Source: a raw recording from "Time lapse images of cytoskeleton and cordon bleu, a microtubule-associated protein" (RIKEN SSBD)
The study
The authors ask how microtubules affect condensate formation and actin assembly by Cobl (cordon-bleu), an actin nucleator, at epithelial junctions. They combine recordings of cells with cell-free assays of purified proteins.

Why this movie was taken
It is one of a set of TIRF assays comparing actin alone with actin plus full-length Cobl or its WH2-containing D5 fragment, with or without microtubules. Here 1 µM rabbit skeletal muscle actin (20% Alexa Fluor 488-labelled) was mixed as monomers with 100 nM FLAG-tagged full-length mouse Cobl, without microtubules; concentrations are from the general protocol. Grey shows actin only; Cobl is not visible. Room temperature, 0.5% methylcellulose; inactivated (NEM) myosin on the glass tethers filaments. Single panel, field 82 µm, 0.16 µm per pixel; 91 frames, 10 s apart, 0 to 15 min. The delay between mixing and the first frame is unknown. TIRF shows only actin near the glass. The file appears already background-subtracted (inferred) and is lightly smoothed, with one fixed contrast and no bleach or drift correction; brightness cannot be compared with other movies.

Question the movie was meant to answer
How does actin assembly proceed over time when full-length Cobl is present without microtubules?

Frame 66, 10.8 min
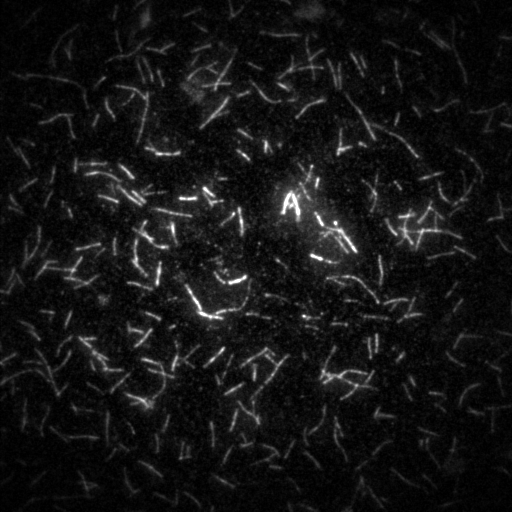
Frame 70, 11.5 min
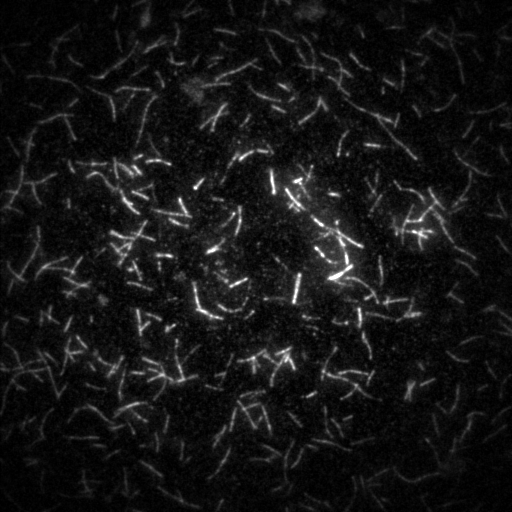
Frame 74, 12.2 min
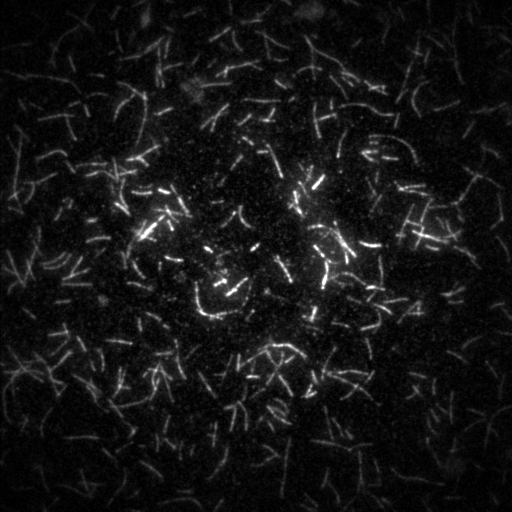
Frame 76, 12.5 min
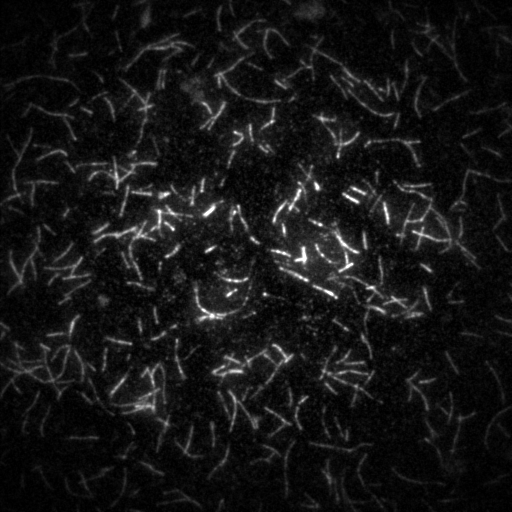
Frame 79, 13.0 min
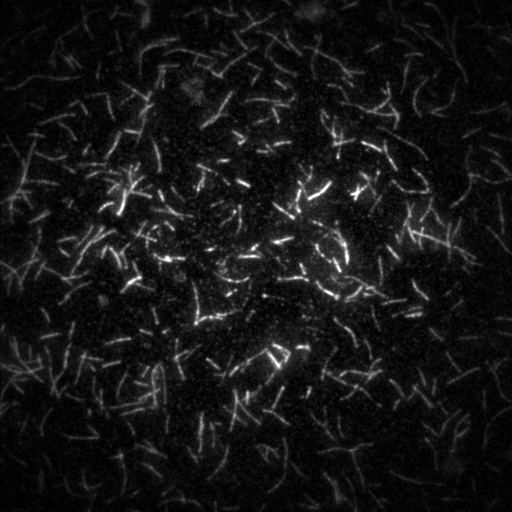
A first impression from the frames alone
Thick arrivals repeatedly open into two or more filaments within tens of seconds. At least four bright, thick objects appear at once and then open: the clump that becomes an A (10.7 to 10.8 min), the thick rod that becomes crossing rods (12.2 to 12.3 min), the Y that separates (13.5 to 13.7 min) and the nearly 6 µm rod that becomes a fork and then two filaments (14.5 to 15.0 min). The notes treat each as a passing contact, but the repeated order, joined on arrival and open later, is a pattern. Inference: some filaments may travel in solution as loose pairs, held by methylcellulose depletion or by weak Cobl contacts, and be pulled apart when myosin on the glass captures them. Chance co-landing becomes more likely as density rises, and only striking cases were noted.

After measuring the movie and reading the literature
Bright actin arrivals sometimes separate into two filaments
Three of the four bright actin clumps named do land and then come apart into separate filaments, but pairs also close and leave, Cobl's D5 fragment gives the same, and whether filaments travelled joined in solution was not tested.

Missing tests first: the solution above the glass, Cobl itself and a methylcellulose-free assay are not in these movies, so joined travel in solution, pulling by myosin and a Cobl bond are untested. The one masked test of direction came out against the claim: 5 of 20 arrivals opened, and 4 of 13 departures played backwards. It was small, with one scorer.

Three of the four named events hold. At frames 65, 82 and 88 a bright object appears within one 10 s interval on nearly empty glass and becomes separate filaments within 10 to 40 s. All three are already branched or armed on arrival. The fourth, at frame 74, is the brief alignment of filaments already crossing there.

Thickness is a poor guide. Newly landed filaments are brighter than residents and fade by a fifth to a quarter over 80 s in the three Cobl movies; bleaching is a likely but untested cause. Many thick arrivals look like single short filaments.

Direction in time is unresolved. Skeleton counts lean to opening: 91 v 55, with 29 of 156 arrivals opening and 3 of 92 departures closing first. With repeats merged, the late period named gives 10/47 v 2/19 (p 0.48), the early period 9/29 v 0/12 (p 0.04), and the three Cobl or D5 movies together 61/199 v 13/93 (summed afterwards). The lean is thus probably real as a measurement, but fading, elongation and rising density push the same way. Closings are still over half as common as openings.

Composite arrivals exceed random landing, 51 v 12, but also in reversed time, 33 v 9, and many are single or pivoting filaments.

Full-length Cobl is not specifically required: D5 gives 24/111 v 6/73 and D5 with microtubules 26/165 v 12/126. Composite fraction was 10 of 92 in one actin-alone movie and 2 of 113 in the other, too few for a control.

Imaging could produce part of this. TIRF projects filaments at different heights onto one plane, so a crossing looks like a thick rod; 10 s sampling hides two separate landings between frames; smoothing and local saturation merge close filaments; and the finding was picked from striking stills.

Best explanation, about 70%: landing, pivoting and reversible overlap of mobile filaments, perhaps with weak depletion pairs. Methylcellulose above 0.2% bundles actin (PMC2443286), and crosslinker-free overlap in TIRF assays is known (PMC3281059). The source paper was not readable.

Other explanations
1. Loose depletion pairs in solution, separated after capture (about 20% as main cause; may be part of the mix). For: opening lean, composite excess, 0.5% methylcellulose above the published bundling threshold (at about ten times more actin). Against: classifier error and pivoting, masked scoring 5/20 v 4/13, solution never imaged.
2. Full-length Cobl holds the pairs (about 4%). Against: D5 opens as often (24/111 v 29/156); composite fraction is not raised over actin alone (51/863 v 10/92 in ctrl2 and 2/113 in ctrl1; few events). A contact shared by the WH2 domains is not excluded; Cobl is not imaged.
3. Measurement bias toward opening: fading lowers thickness after arrival; elongation (about 10 subunits/s at 1 uM, about 1.7 px per frame, established rates) lengthens skeletons over 30 s; density rises. May explain part or most of 91 v 55; not separated. Thin arrivals show no one-frame lengthening, which counts against it at that lag.
4. Chance co-landing within 10 s: explains some; estimate 12 of the 51, so it falls short unless most composites are misclassified.
5. One filament bent or severed: not favoured where arms cross or branch (frames 65, 88).

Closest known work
Nearest: PMC3281059 (opened passages): in actin TIRF assays methylcellulose and Mg2+ bundle filaments without crosslinkers, scored as overlap of two or more filaments, seen after 30 min at 1 mM Mg2+. Same: crosslinker-free pairing in TIRF. Differs: 0.25% methylcellulose, no Cobl, formation rather than separation after landing. Left as new: only the arrive-then-open order, which is not established here.
PMC2443286 (opened passages): methylcellulose bundles F-actin above 0.2% w/v, bundle network at 0.5%. Same additive and concentration; differs: about 9.5 uM actin, bulk, no landing.
PMC9479110 (opened passages): fascin bundling in 0.5% methylcellulose, onset limited by diffusional encounters, overlap needed to resist separation. Differs: fascin, diluted preformed filaments.
PMC4559358 (abstract only): Cobl nucleation and calmodulin. PMC8662701 (abstract only): crowding and ions in actin bundles.

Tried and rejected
Brightness-based counts: biased by fading; in ctrl1 they ran the other way (26 openings, 37 closings). Skeleton counts: significant in CoblFL and D5, but with repeats of one object and open to elongation; at >=1.5x growth D5+MT (40 v 37) and ctrl2 (12 v 13) show no lean. Merged counts: one of ten comparisons reached p 0.04, outside the period named. Composite excess: classifier admits singles, and its null used only straight singles, which inflates the ratio. One-frame skeleton test: only 6 thick departures. Actin alone as control: too few arrivals and low mobility (0.05 and 0.09 new ridge per frame). Not run: masked manual count of all composites; an elongation-corrected opening test; no-methylcellulose and labelled-Cobl assays (no such data opened).

